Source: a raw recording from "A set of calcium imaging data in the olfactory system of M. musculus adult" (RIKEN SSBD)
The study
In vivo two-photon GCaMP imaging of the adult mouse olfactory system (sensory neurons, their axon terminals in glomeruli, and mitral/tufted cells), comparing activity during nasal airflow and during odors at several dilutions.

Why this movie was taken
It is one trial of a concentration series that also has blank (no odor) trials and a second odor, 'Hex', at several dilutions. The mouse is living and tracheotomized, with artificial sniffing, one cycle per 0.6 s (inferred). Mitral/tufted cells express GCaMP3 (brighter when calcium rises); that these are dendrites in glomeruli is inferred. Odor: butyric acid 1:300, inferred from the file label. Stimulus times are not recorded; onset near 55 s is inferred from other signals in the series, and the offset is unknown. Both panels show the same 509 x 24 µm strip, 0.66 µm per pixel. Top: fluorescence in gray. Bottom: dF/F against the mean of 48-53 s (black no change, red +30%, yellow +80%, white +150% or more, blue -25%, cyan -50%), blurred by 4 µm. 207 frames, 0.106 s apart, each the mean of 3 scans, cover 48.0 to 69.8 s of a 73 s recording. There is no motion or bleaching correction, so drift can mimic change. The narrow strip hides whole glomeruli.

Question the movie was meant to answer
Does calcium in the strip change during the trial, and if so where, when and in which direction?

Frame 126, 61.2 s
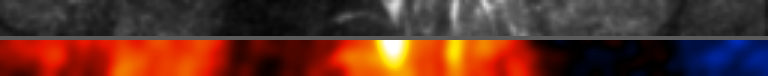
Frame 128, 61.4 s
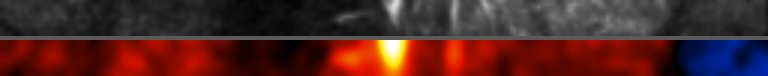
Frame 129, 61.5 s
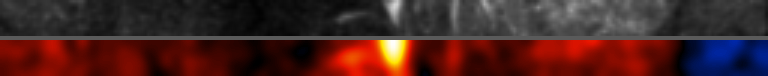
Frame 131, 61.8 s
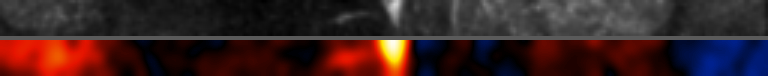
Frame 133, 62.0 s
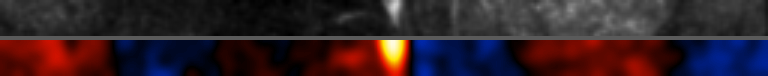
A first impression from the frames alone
Tufts that ignore the odor fire a sniff-locked offset response as their neighbour's calcium collapses. Frames: this unit stays near baseline from 55 to 60.9 s beside a group at 70-120%. It then rises to about 25-30% at 61.1-61.2 s, again at 61.8 s (nearly 40% at its core) and at 62.4 s, about one sniff apart, before fading. The first rise comes while the first group is still falling through about 40%, so spillover light would predict the opposite sign. Earlier notes report similar rises in Hex trials and much smaller ones in a blank. Inference: each airflow pulse is transiently over-effective, perhaps through release from lateral inhibition. A receptor-level off response or late-arriving odor is also possible. A response after odor in an otherwise silent glomerulus could mark odor ending.

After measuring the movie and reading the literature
A quiet glomerulus answers when odor seemingly ends
In 2 of 2 trials with strong odor, and beyond normal fluctuation in 0 of 2 weaker trials and 0 of 1 blank, one patch of olfactory bulb output dendrites that had stayed near resting calcium brightened for a few sniffs at about the time the odor seems to end.

Offset-locking and cause could not be tested: there are no valve times, no changed odor duration and no recording of this glomerulus's sensory terminals. What follows is one mouse, one trial per condition.

A stretch of mitral/tufted dendrites at the left end of the strip, perhaps part of one glomerulus, stays near resting calcium through about six seconds of butyric acid while its neighbour is strongly active. Near 61 s the neighbour gives a last, reduced sniff response and collapses. The quiet unit then rises on three sniff cycles, to 26%, 29% and 25%, and fades over two more. The sniff-averaged rise is 16 points; the largest value in comparison windows is 9. Spillover would have the opposite sign, and the image does not shift then. The rise is also present in the raw gray panel.

The response appears in 2 of 4 odor trials: butyric acid and Hex, both 1:300. The two weaker Hex trials (4 and 5 points) and the blank (2) are within fluctuation. The blank has small single peaks near 55.4 and 61.4 s, so switching may contribute.

'Ignores' is incomplete. During butyric acid the unit's small sniff ripple nearly vanishes, 2.6% to 0.5%. It is tempting to call this masking followed by rebound, but the counts speak against it. In Hex 1:300 the ripple stayed and the rise still came. The right unit lost its ripple in 3 of 3 Hex trials and rose in none.

Release from the neighbour's inhibition fares no better as a general cause. In Hex 1:300 the neighbour was not strongly active, and rose by 13 points itself. A third region rose in 3 of 3 Hex trials by 14-16 points, with no loss at weaker dilutions. Several units thus brighten near 61 s, each with its own odor pattern. Inhibition from unseen glomeruli, receptor-level rebound, the last trace of odor, or a fixed delay from onset all remain.

OFF responses are known. In PMC3578271, juxtaglomerular cells and 2% of responding glomerular regions brighten at odor end, verified by varying duration. In PMC6397952, some mitral/tufted cells signal concentration decreases on single sniffs. What is left as new is modest: sniff pacing of such a response in output-cell calcium, in two trials. The likely source paper was not readable and may plot it.

Verdict: the observation is real, a new case of a known kind, and its proposed mechanism is not established.

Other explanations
1. Bulbar release from inhibition by unseen glomeruli, 35%. For: late, spread over several units, unit-specific. Against: no mean suppression of the left unit beforehand, and ripple loss fails to predict the response. Source untestable in a narrow strip.
2. Receptor-neuron inhibition and rebound, 20%. For: ripple loss in butyric acid. Against: none in Hex 1:300, and the right unit shows loss without rebound. No terminal data.
3. Falling odor tail exciting a unit not excited by strong odor (non-monotonic tuning, PMC11908152), 20%. For: starts as driven units decline. Against: no clear excitation during Hex 1:900 (0.040) or 1:2700 (0.039); weaker butyric acid not opened.
4. Fixed-delay response about 6 s after onset, 10%. Not excluded: all trials appear to share one duration.
5. Valve, airflow or late contaminant, 10%. For: small blank peaks. Against: blank rise 0.024 against 0.160 and 0.132, and lasting several sniffs.
6. Spillover, drift, focus or processing, under 5%. Wrong sign for spillover, no matching in-plane shift; focus unmeasured. Averaging 3 scans and 4 um blur cannot create a rise lasting about 2 s and spanning about 60 um. The excerpt (a strip, ending at 69.8 s) hides the rest of the glomerulus and other active units.

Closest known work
PMC3578271 (opened), the nearest: mouse juxtaglomerular OFF calcium responses, shown to follow odor end by varying duration; 3% of responding cells and 2% of 91 responding glomerular regions were OFF. Same: OFF calcium in the glomerular layer. Differs: synthetic dyes in mixed cells; no sniff-resolved OFF response in the passages read. Left as new: sniff pacing of such a response in mitral/tufted GCaMP signal, in 2 trials.
PMC6397952 (opened): a subset of mitral/tufted cells signals concentration decreases within a sniff. Same: output cells, per-sniff signal. Differs: spikes, concentration steps.
PMC11908152 (opened): suppressed and non-monotonic mitral/tufted glomeruli; supports the odor-tail rival; no OFF response in the passages.
PMC3610170 (opened): sniff bursts at odor offset can produce apparent responses; here sniffing is artificial.
PMC7378796 (opened): sniff-locked calcium in receptor and output neurons; no OFF response found.
PMC8059884, PMC8578712 (opened): diverse glutamate drive; no OFF rebound in the passages; the first cites Balu and Strowbridge on mitral rebound (not opened).
PMC7335155 (opened): antagonism in receptor neurons; cites Inagaki et al. 2020 on receptor-neuron inhibition (not opened).
PMC4219419, PMC8275716, PMC5719977 (opened): no match to offset terms. PMC4633092: not available.

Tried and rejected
Spillover from the neighbour: wrong sign, and subtracting it does not restore the ripple. In-plane drift: no matching shift. Neighbour collapse as necessary trigger: fails in Hex 1:300. Ripple loss as predictor of the response: fails for the left unit in Hex 1:300 and for the right unit in 3 of 3 Hex trials. General growth with concentration: fails for the third region. Consistent phase delay: butyric acid only. My first report said motion was excluded by opposite signs in adjacent regions in both strong-odor trials; that is wrong, since in Hex 1:300 the neighbour also rose. The remaining argument is unit specificity: in that trial x 230-330 and x 410-520 changed by 0.004 and 0.002. First registration run failed with a software error, repeated in a check. Not testable here: weaker butyric acid (no such movie listed), duration, airflow stop, terminals, repeats.

